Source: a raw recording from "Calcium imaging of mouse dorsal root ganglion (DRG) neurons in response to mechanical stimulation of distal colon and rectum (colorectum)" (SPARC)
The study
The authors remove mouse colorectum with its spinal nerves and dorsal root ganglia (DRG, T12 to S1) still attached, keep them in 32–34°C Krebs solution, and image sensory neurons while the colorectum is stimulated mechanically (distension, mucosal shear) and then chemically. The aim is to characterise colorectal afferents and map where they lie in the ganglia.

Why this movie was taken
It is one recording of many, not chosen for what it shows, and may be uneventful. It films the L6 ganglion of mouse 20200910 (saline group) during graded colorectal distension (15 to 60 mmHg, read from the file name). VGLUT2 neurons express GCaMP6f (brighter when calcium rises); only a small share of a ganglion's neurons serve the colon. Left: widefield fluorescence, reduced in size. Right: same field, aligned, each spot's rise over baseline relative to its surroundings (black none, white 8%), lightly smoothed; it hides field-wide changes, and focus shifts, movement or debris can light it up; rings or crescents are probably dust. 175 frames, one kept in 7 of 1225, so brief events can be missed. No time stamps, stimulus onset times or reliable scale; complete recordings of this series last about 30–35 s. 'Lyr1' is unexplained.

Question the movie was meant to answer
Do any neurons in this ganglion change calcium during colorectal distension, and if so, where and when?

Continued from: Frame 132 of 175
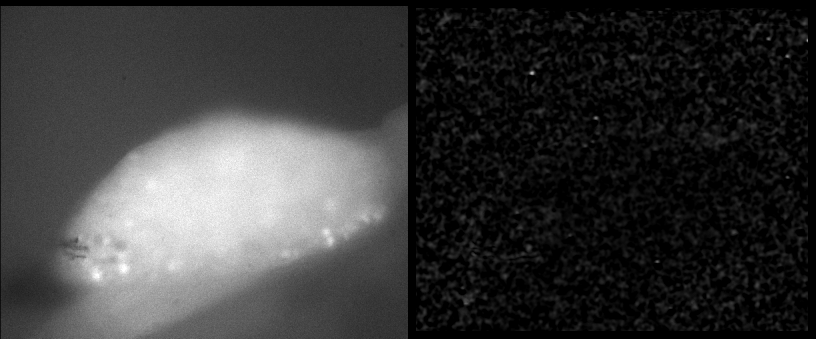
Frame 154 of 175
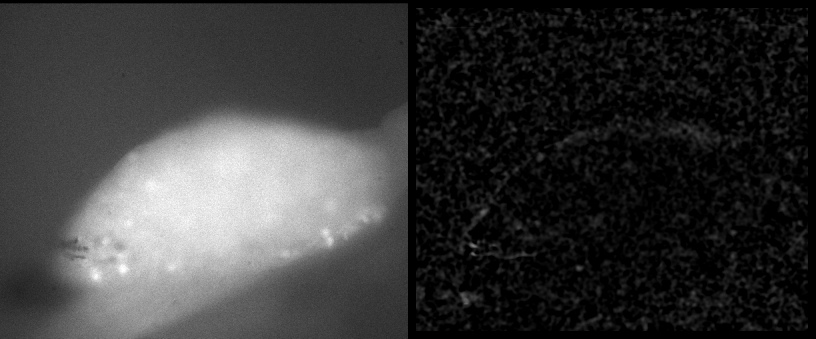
The left-half neuron probably gives another weak calcium transient just after the last pressure step. Its soma-sized patch peaks about 0.2-0.4 s into the interval, then fades over roughly 1.5 s, if this is a full 30-35 s recording. The ganglion is still creeping back to rest, so refocusing may contribute, but the patch rises and falls whereas the settling goes only one way. The peak is a little over half that of its burst in the third step. Coming after pressure has probably fallen, it fits irregular spontaneous firing better than a stretch response, although an off-response cannot be excluded from one event.

As the ganglion settles, its upper and left margins light up within the first second or so, and this outline then wavers without growing steadily. The left-end streak returns with it but traces only edges, while the somata there do not fill in as firing cells should. The marginal spot on the upper left comes and goes within the lit outline, again favouring position. A lower-margin soma in the right-end cluster is faintly raised, as in earlier rests.

The formerly active right-end neuron stays near baseline.

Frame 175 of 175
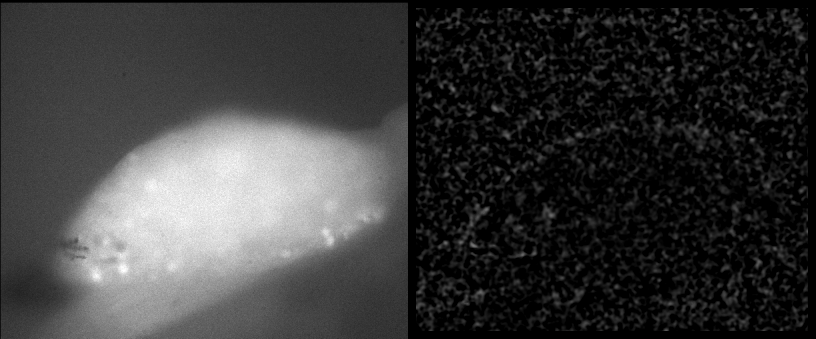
The left-half neuron probably fires again in the last few seconds, with the ganglion at rest and the pressure steps apparently over. Its soma-sized patch rises and partly fades about 1.5 s before the end, if this is a full 30-35 s recording, then climbs again over the last second to about its level in the third step. The flicker that strengthens across the whole field in the final frame, probably because smoothing has fewer frames to average there, does not explain it, since the patch is clear in the calmer frames before and the raw fluorescence rises too. The ganglion stays in place, and its faint outline and left-end streak persist without a coordinated rise, so movement is a poor explanation. Recovery from the last rise cannot be followed.

This cell has now brightened before the first step, during the third and after the last, which points to irregular spontaneous activity more than to distension. The formerly active right-end neuron stays quiet, consistent with a return to baseline: its calcium was high before the first step and fell through the steps without following them. No neuron shows a clear stretch-linked response, but sparse sampling could have missed short ones, and signals that copy the displacement could hide others.

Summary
The L6 ganglion holds sensory somata; only a few serve the colorectum. Gut stretch should trigger spikes that open somatic calcium channels and brighten GCaMP6f. Times assume a full 30–35 s recording.

The ganglion shifts four times and returns each time: frames 7–31, 40–64, 73–97 and 105–129. Each displacement lasts 4–5 s and is larger than the last, about 1 : 1.5 : 1.8 : 2.4. Two other recordings of this ganglion move at the same frames. An L5 ganglion from another mouse moves less but at nearly the same times, and an L6 ganglion under mucosal shear shows no such steps. The shifts therefore very probably mark the four pressure steps (15, 30, 45, 60 mmHg, 5 s each in earlier work, PMC6513768).

One right-end neuron is already high at frame 1. At matched rest positions its contrast with its surroundings falls from 33% (frames 1–6) to 25% (33–39), 12% (66–72), 8% (100–104) and 6% at the end; neighbours change far less. A dim left-half neuron brightens briefly around frames 4–10, 85–103, 133 and 167–175. The left-end spots and streak, and the right-end neighbours, follow position.

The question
Two neurons change calcium, but neither clearly responds to distension. The right-end cell was raised before the first step and declines through all four without following them. The left-half cell starts to brighten before the first step, stays quiet in the second, fires about 2 s into the third, gives no clear response in the fourth, and fires again after the last. That pattern looks spontaneous. No convincing step-locked recruitment appears, although responses that are brief, field-wide or masked by the displacement could be missed. The pressure timing is inferred from movement, not recorded.

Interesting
1. The right-end neuron's decline takes over 10 s: slow at first, then halving about every 4 s, whereas GCaMP6f in DRG somata usually recovers within 1–2 s (PMC6513768). The slow start could be tapering firing or indicator near saturation. Sure of the decline, unsure of its cause. Test: record for longer before distension, record spikes simultaneously, then silence the axon with tetrodotoxin or nerve block.

2. The displacement grows with each step, probably because the filling colon tugs the ganglion through its nerve. This gives a stimulus clock for recordings without time stamps, but it also creates false graded "responses" at bright somata. Confident of the timing, less of the mechanism. Test: record pressure with the images, and repeat with the nerve slackened.

3. The left-half neuron has little resting fluorescence, so bright somata need not be the active ones. A cell at nearly the same spot also flashes irregularly in the two other recordings of this ganglion, probably the same neuron. Moderately confident. Test: record at full frame rate without distension, then block input from the colorectum to see whether the firing persists.

